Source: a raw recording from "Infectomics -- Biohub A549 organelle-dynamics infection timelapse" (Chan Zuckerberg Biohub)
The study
Live A549 human lung adenocarcinoma cells carrying fluorescent reporters are filmed over time on Mantis, a correlative label-free and light-sheet microscope. With this marker the archive holds 45 fields of cells given dengue virus at MOI 5 (five wells) and 9 uninfected fields (one well). Fields of one well can overlap, so they are not independent replicates.

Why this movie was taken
It is one dengue field of this collection, not chosen for what it shows, and may be uneventful. Left panel: light-sheet fluorescence, green = SEC61B (endoplasmic reticulum), magenta = pAL40 (viral infection reporter). From general knowledge, not the record, flavivirus sensors of this kind are anchored in the endoplasmic reticulum and move into the nucleus once cut by the viral protease. Right panel: label-free phase of the same field, one plane. 67 frames, 30 min apart, 3 to 36 h after infection (taking the archive's time as the first frame); 0.227 µm per pixel. Fluorescence is a projection that may not span the cells' whole depth, reduced in size, gamma 0.7, fixed contrast; the brightest parts can saturate. Bleaching, drift and focus are uncorrected.
Question the movie can be used to ask: do the distribution and brightness of the reporter and the ER marker, and the cells' shape and number, change over this period, and if so when and in which cells?

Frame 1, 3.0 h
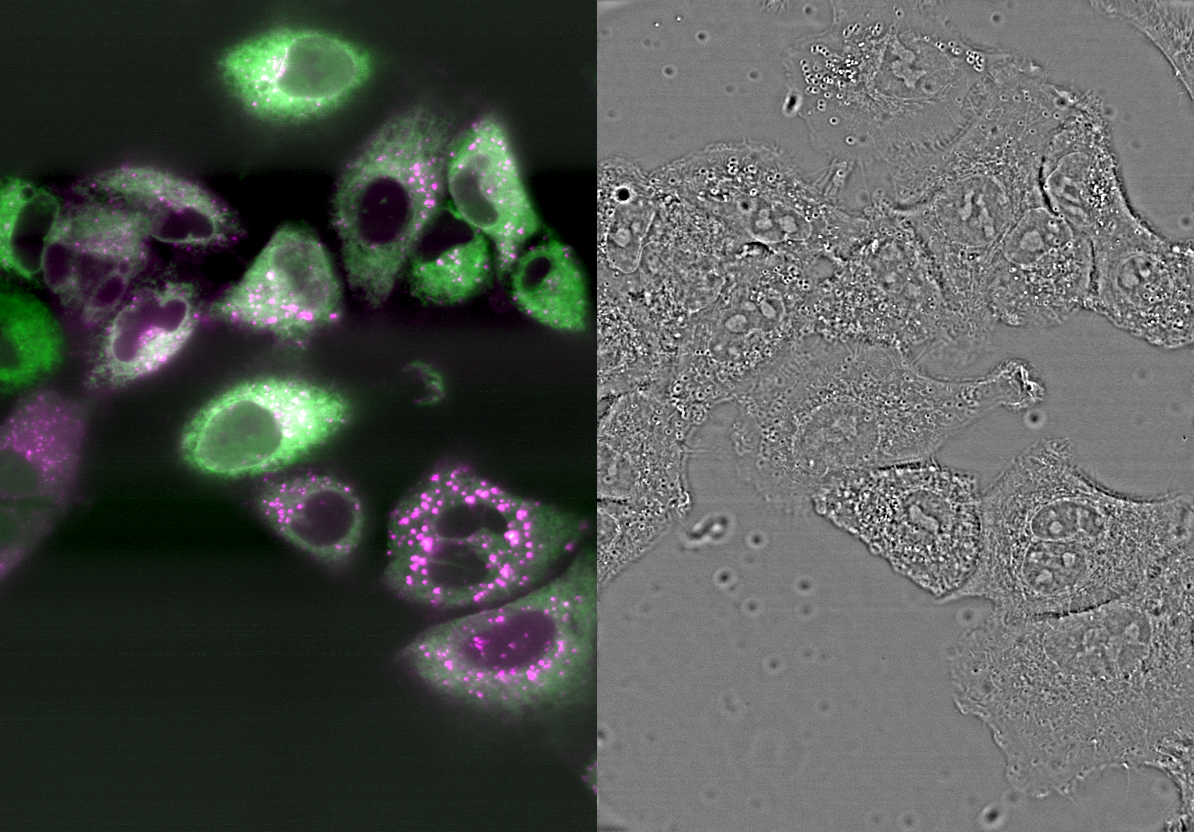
These A549 lung epithelial cells carry SEC61B, a subunit of the ER's protein-translocation channel, which marks the membrane network where secretory and membrane proteins are made. Dengue depends on that network: its genome is translated into one polyprotein threaded through ER membrane, partly cut by the viral protease NS2B-NS3, and replication then takes place in invaginations of the ER. The pAL40 reporter, if it works like other ER-anchored flavivirus sensors, would stay in the cytoplasm until that protease releases it into the nucleus, so the movie asks which cells reach that stage and what happens to their ER and shape.

At 3 h the cells look healthy: they are spread in a loose island with open space beside it, with distinct nucleoli in phase. SEC61B fills the cytoplasm, densest beside the nucleus and tracing some nuclear envelopes, and its level varies widely between cells. pAL40 is mostly diffuse over the ER or in cytoplasmic puncta, perhaps aggregates or lysosomal material, and most nuclei are comparatively dark. A few nuclei, including one low in the island and one at its left side, already carry some pAL40 signal. This early, that is probably baseline leakage or overlying cytoplasm rather than viral cleavage, so infection cannot yet be assigned to any cell.

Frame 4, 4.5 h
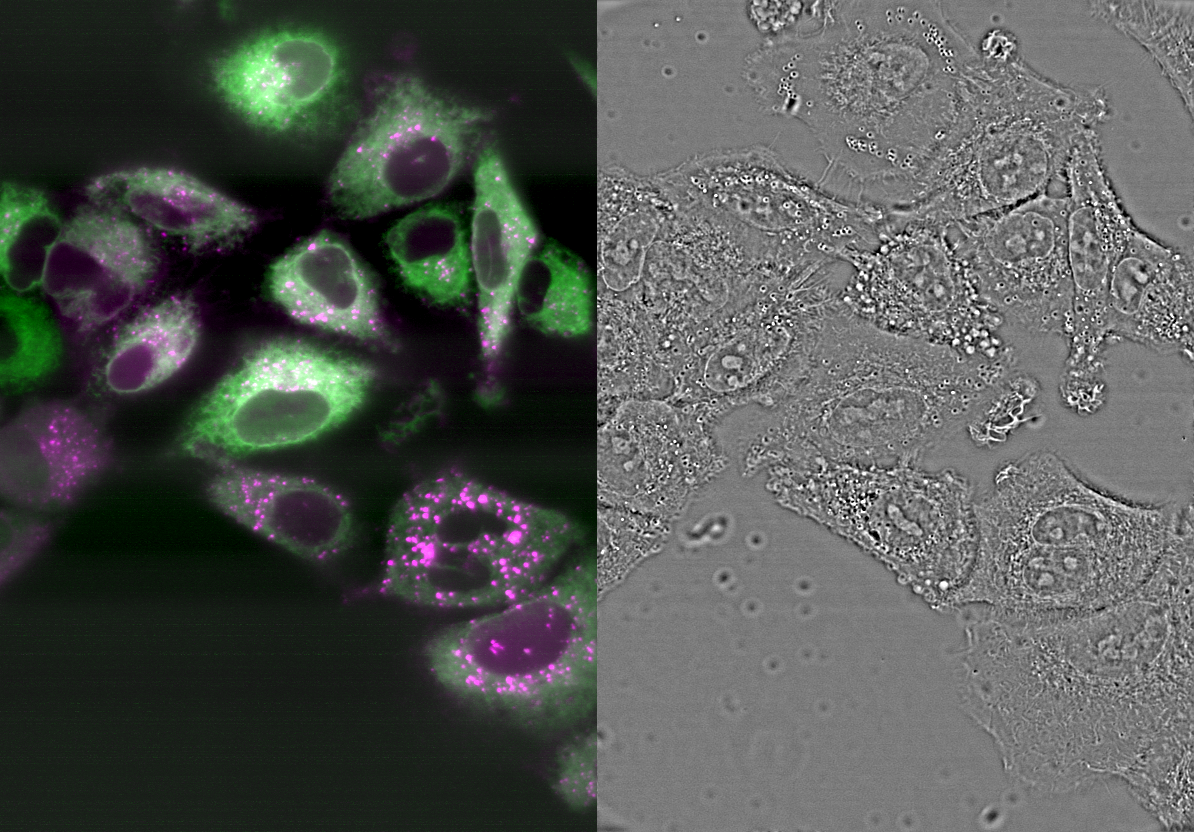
The cells spend this interval crawling and reshaping, with no convincing sign of viral protease activity. The cell at the centre of the island draws in and rounds through 4.0 h, then spreads again with a blebbed edge; it does not divide, so this is probably a contraction and re-adhesion cycle. Toward the island's right edge, a neighbour narrows into a spindle with a ruffled tip, and its nucleus elongates with it, as expected when the cytoskeleton pulls on both. Ruffles come and go at other free edges, as in motile uninfected A549 cells.

The ER follows each cell's shape: SEC61B appears denser as the central cell compacts, so that brightening probably reflects thickness rather than new ER. pAL40 puncta rearrange, but no nucleus clearly fills. The lowest large cell keeps its nuclear haze and bright specks, already present at 3 h, which favours baseline signal over new cleavage. That fits the early time, when little viral protease is expected.

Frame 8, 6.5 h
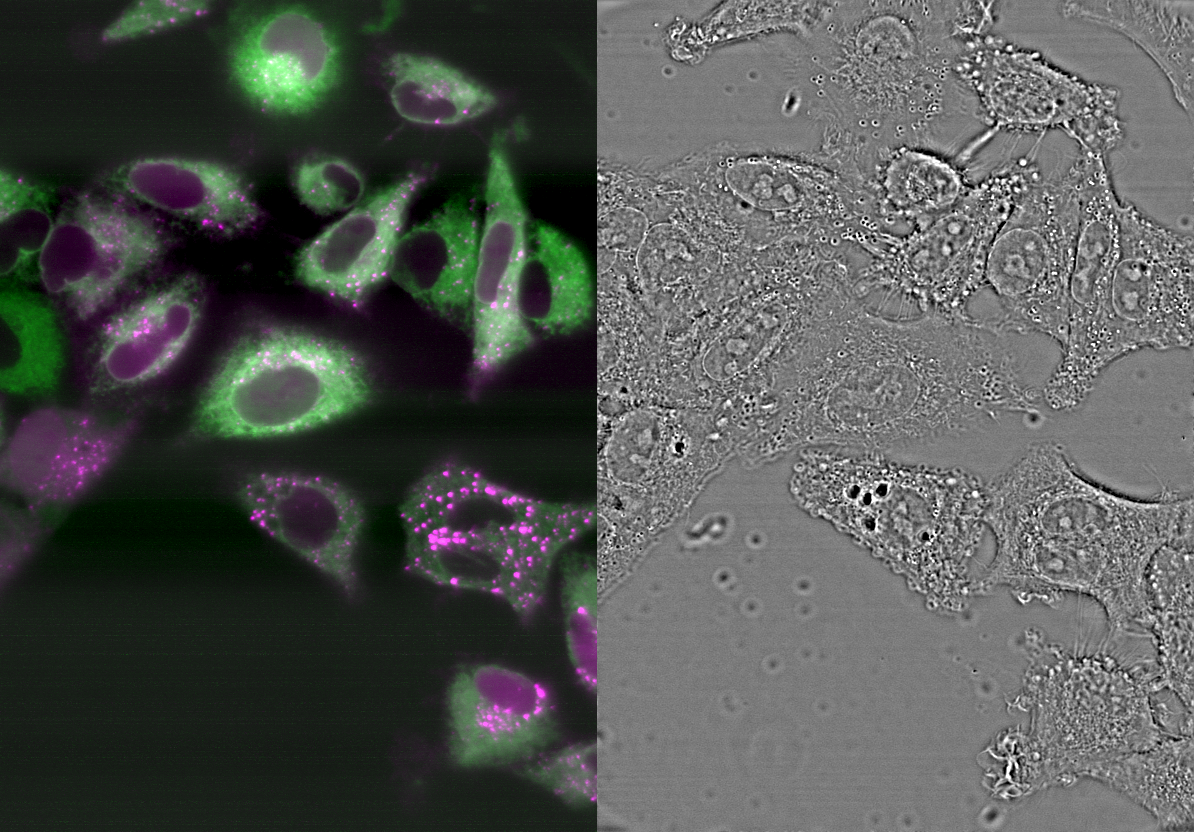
Two cells complete mitosis here, so some cells in the dengue-exposed field are still cycling. The flat upper cell rounds by 6.0 h, anchored by retraction fibres, with SEC61B displaced to a peripheral ring, as expected when chromosomes and spindle exclude the ER. By 6.5 h its two daughters respread, still apparently joined by a thin bridge, each with SEC61B around a reformed nucleus. The large lowest cell rounds in parallel and gives a daughter nearer the open space and, probably, another at the edge of the view.

Both of those lower daughters have pAL40-rich nuclei, whereas the upper pair's stay comparatively dark. The lower mother's nuclear signal preceded mitosis, so its daughters probably re-imported an inherited soluble pool; this need not mean new viral cleavage. Her bright specks now cluster mainly beside one daughter's nucleus.

Dark vesicles enlarge in one lower cell, perhaps vacuoles or lipid droplets, but its nuclear pAL40 barely changes.

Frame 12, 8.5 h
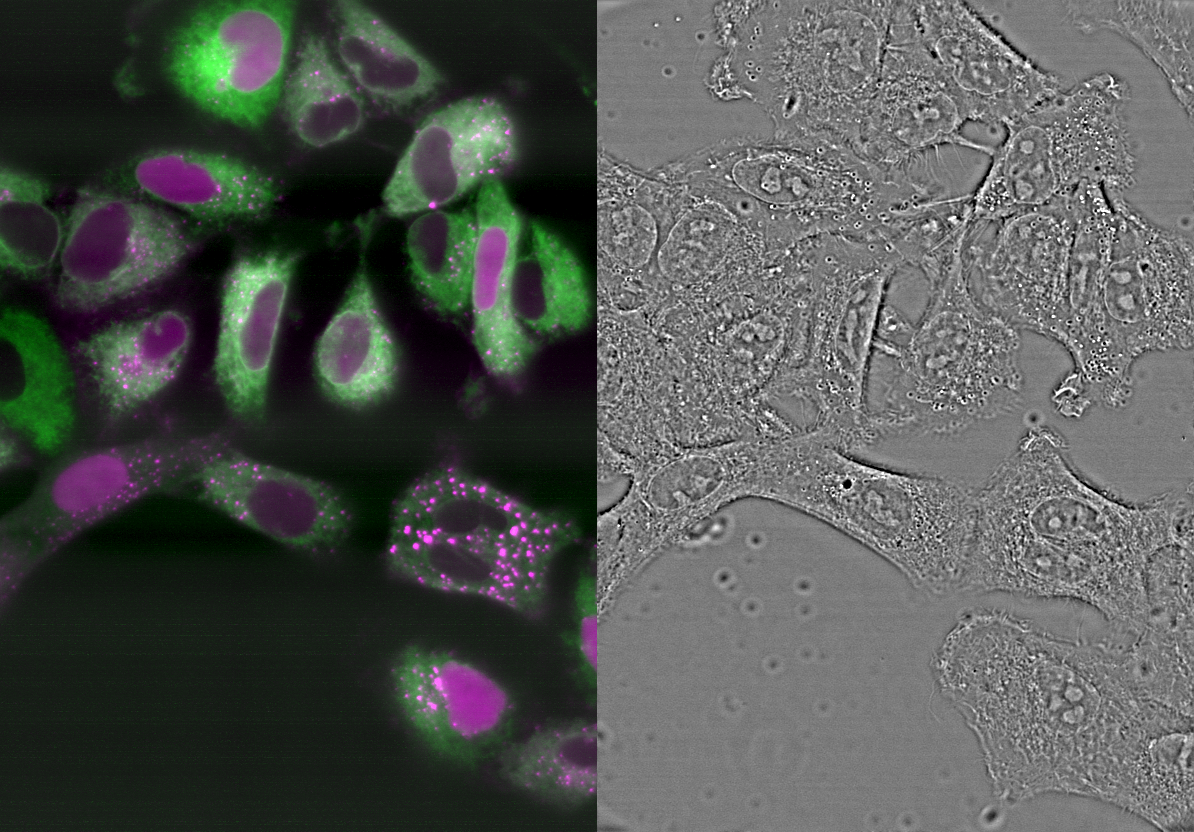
Several nuclei now gain pAL40 progressively, the first pattern here that fits viral protease releasing the reporter. The oval nucleus in the upper left of the island, whose signal roughly doubles, the right-edge spindle cell's nucleus and that of the topmost SEC61B-rich cell brighten over the two hours, while neighbours, including the punctate binucleate cell, stay dark. That selectivity argues against a field-wide imaging change. Leakage is also unlikely to explain it, because nuclei in uninfected fields of this experiment stay at about half their cytoplasm or less at this age. An ER-anchored sensor in other dengue-infected cells likewise began to enter nuclei near 8 h (PMC9640912). Early infection is therefore the likeliest reading, though nothing here marks virus directly.

The flat central cell still enters mitosis: it rounds by 7.5 h with SEC61B excluded from the chromosome region, and by 8.0 h has two daughters with SEC61B-lined nuclei. Fine SEC61B strands crossing those nuclei are probably envelope folds left by reassembly. The daughters respread by 8.5 h, their nuclei only moderately pAL40-positive.

In the lower cell, dark vesicles gather into one SEC61B-free body by 7.5 h, which then shrinks. This favours fluid-filled vacuoles, perhaps fused macropinosomes, over lipid droplets.

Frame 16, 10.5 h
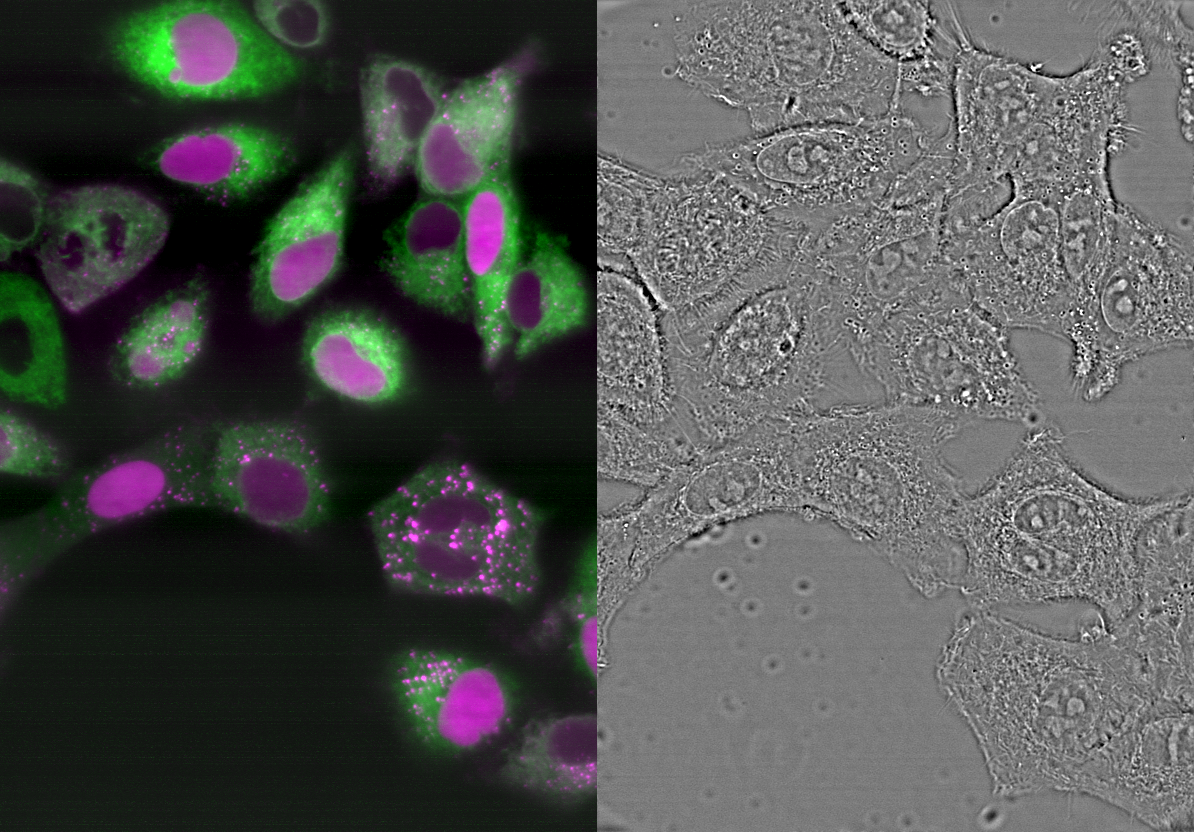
Soluble pAL40 keeps accumulating in a subset of nuclei, which strengthens the case for viral protease activity without proving it. The two sisters born near 8.0 h in the island's centre brighten together and gradually, their nuclear signal about doubling by 10.5 h. Re-import after mitosis could explain the start, but continued release of reporter probably adds to it; nuclear reshaping may contribute. The right-edge spindle, upper-left oval and lower arched cells also brighten. The punctate binucleate cell joins them faintly: both its nuclei now stand slightly above the diffuse cytoplasmic signal, although its puncta remain far brighter. In one sister, dense SEC61B sits beside an indented nucleus, perhaps early ER reorganisation or just normal perinuclear crowding.

At the island's left, a cell enters mitosis. Its nuclear envelope folds inward by 9.5 h; by 10.5 h the nuclear outline has gone, its pAL40 has spread into the cytoplasm, and irregular areas, probably condensed chromosomes, exclude both markers. Its nuclear pool was therefore mostly soluble.

The small punctate cell below it draws in. Its nucleus has been unequally lobed since the first hours, and its nuclear signal now appears as two separate patches with ER and puncta between them, so this is probably deeper lobing or ER crossing over the nucleus rather than new fragmentation.

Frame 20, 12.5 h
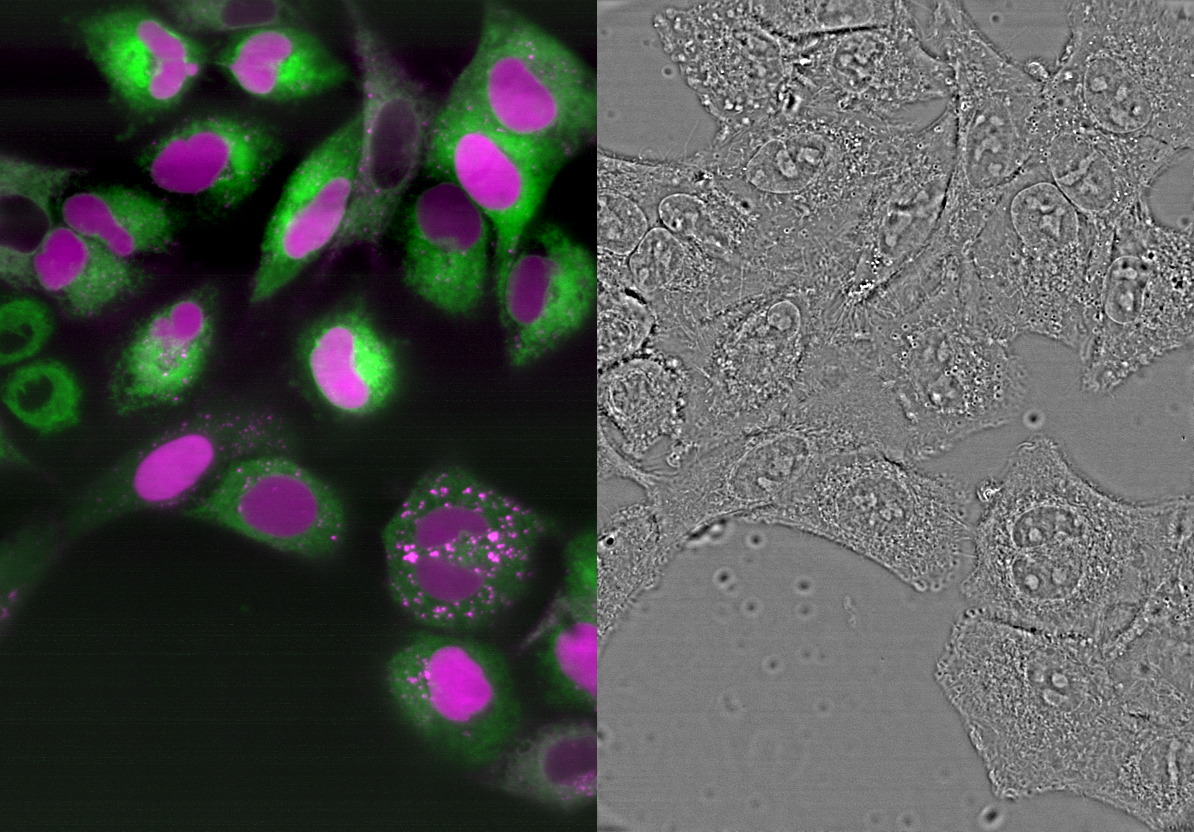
Reporter release now looks more convincing, because pAL40 leaves the cytoplasm as it enters the nucleus. In the upper-right cell, cytoplasmic pAL40 overlapping SEC61B falls by about half between 11.0 and 12.5 h, while the nucleus brightens sharply up to 12.0 h and then levels off. That exchange fits viral protease cutting an ER-anchored pool better than new expression or thickness. The punctate binucleate cell shows the same shift more quietly: both nuclei now stand clearly above the diffuse cytoplasm, while its bright puncta stay outside them. The slender neighbour keeps its cytoplasmic pAL40 and a dark nucleus, so it shows no sign of cleavage.

Three divisions help separate re-import from release. The left cell has two daughters by 11.0 h, and their nuclei refill by 11.5 h; the topmost cell rounds at 11.5 h and has two pAL40-rich, lobed daughter nuclei by 12.0 h. The left-edge cell, with little visible pAL40, rounds and divides by 12.5 h into daughters with dark nuclei. Mitosis therefore redistributes an existing soluble pool without creating one, and pAL40-positive cells can still divide.

Dense SEC61B still fills the dent in the central sister's kidney-shaped nucleus. The small punctate cell's two patches come together as unequal lobes, favouring a lobed nucleus over death by fragmentation.

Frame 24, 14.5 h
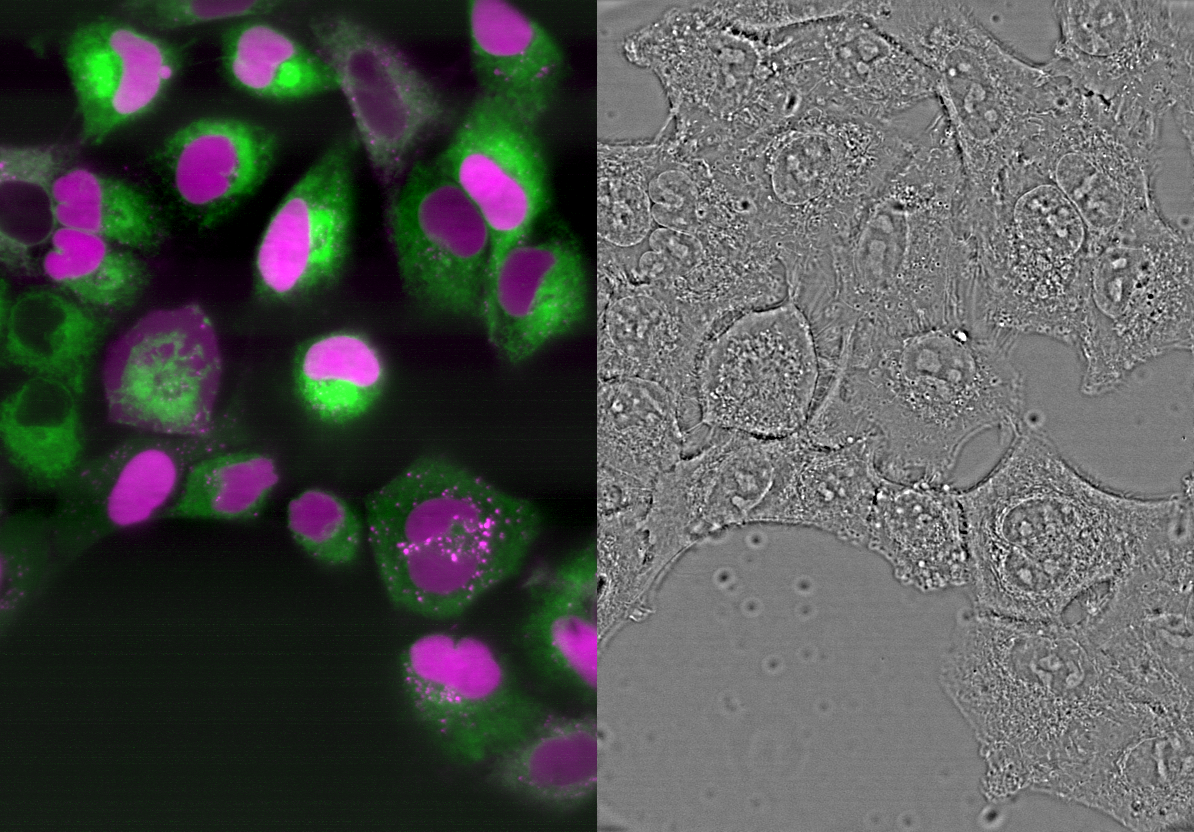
Reporter-positive cells keep dividing while several gather their ER beside the nucleus. The arched lower cell shows a metaphase plate at 13.5 h, with pAL40 dispersed, and by 14.0 h its two daughters have already reconcentrated pAL40 in their nuclei: re-import again.

In the small punctate cell, the nuclear lobes draw together by 14.0 h with a SEC61B-lined fold between them. By 14.5 h the nuclear outline is lost, pAL40 floods the cytoplasm out to an ER-poor rim, and SEC61B withdraws into a tangled central mass with dark gaps, probably chromosomes. This looks like mitotic entry, though nuclear rupture is not excluded until daughters appear.

SEC61B condenses into a compact mass against the nuclei of the central sister and one topmost daughter, and crowds beside the nucleus of the central sister's elongated twin. In other cells dengue and Zika viruses gather ER into perinuclear replication compartments (PMC10754076), so viral remodelling could do this, but so could SEC61B overexpression or crowding; the pAL40-bright cell at the lower margin has no such mass. The slender cell and left-edge daughters keep dark nuclei.

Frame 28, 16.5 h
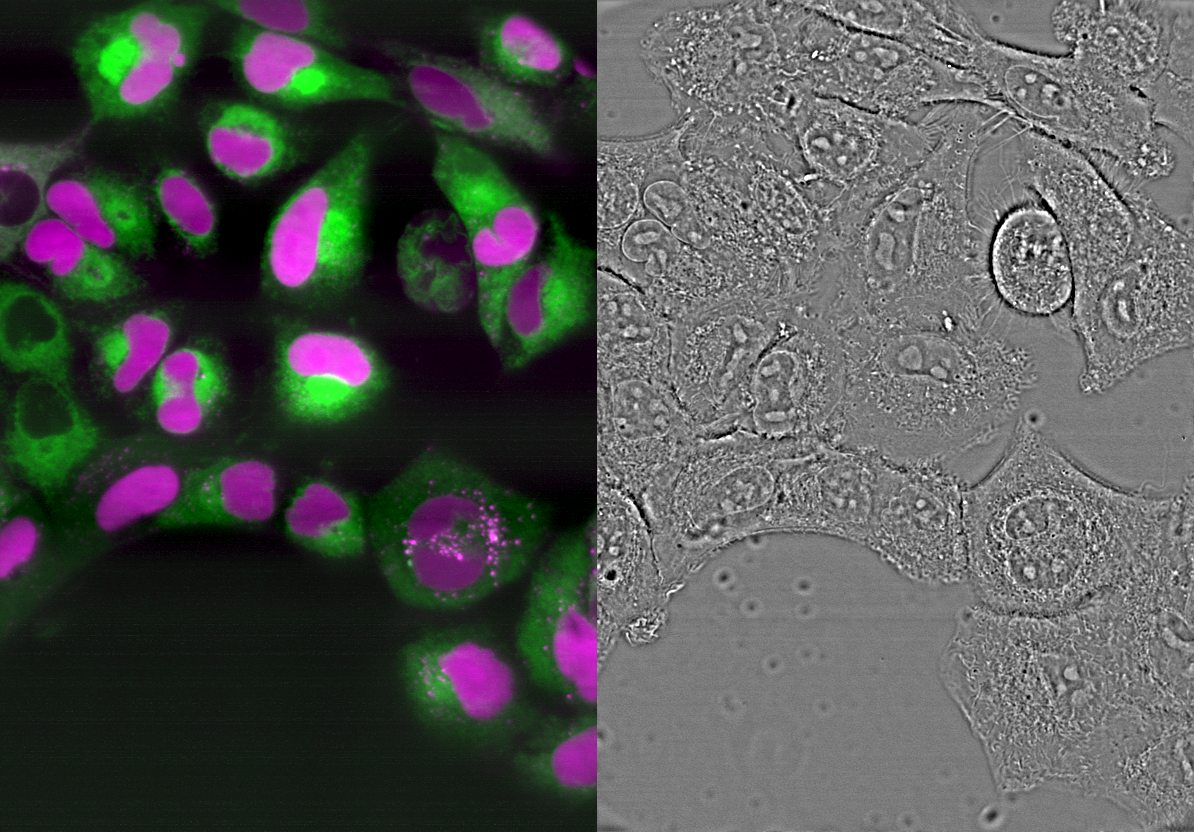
The slender cell near the top, until now the clearest cell without cleavage, begins moving pAL40 into its nucleus. From 15.0 to 16.5 h its nucleus brightens past the cytoplasm, which loses some pAL40, and no mitosis intervenes. That fits a later onset of viral protease activity, although baseline leakage is possible. The SEC61B-positive left-edge daughters keep dark nuclei.

Division continues in reporter-positive cells. The small punctate cell has two blebbing daughters at 15.0 h, ruling out nuclear rupture; their nuclei refill by 15.5 h, then one pinches into lobes, probably inheriting the mother's misshapen nucleus. The upper-left oval cell rounds at 15.5 h and divides by 16.0 h, leaving one daughter visibly richer in SEC61B. The dimmer right-hand cell retracts and rounds by 16.5 h, its SEC61B folded around a region without a nuclear outline: probable mitotic entry. Its neighbour's nucleus meanwhile becomes deeply indented.

The central sister's dense ER persists against its nucleus, so it is stable rather than a passing shape change.

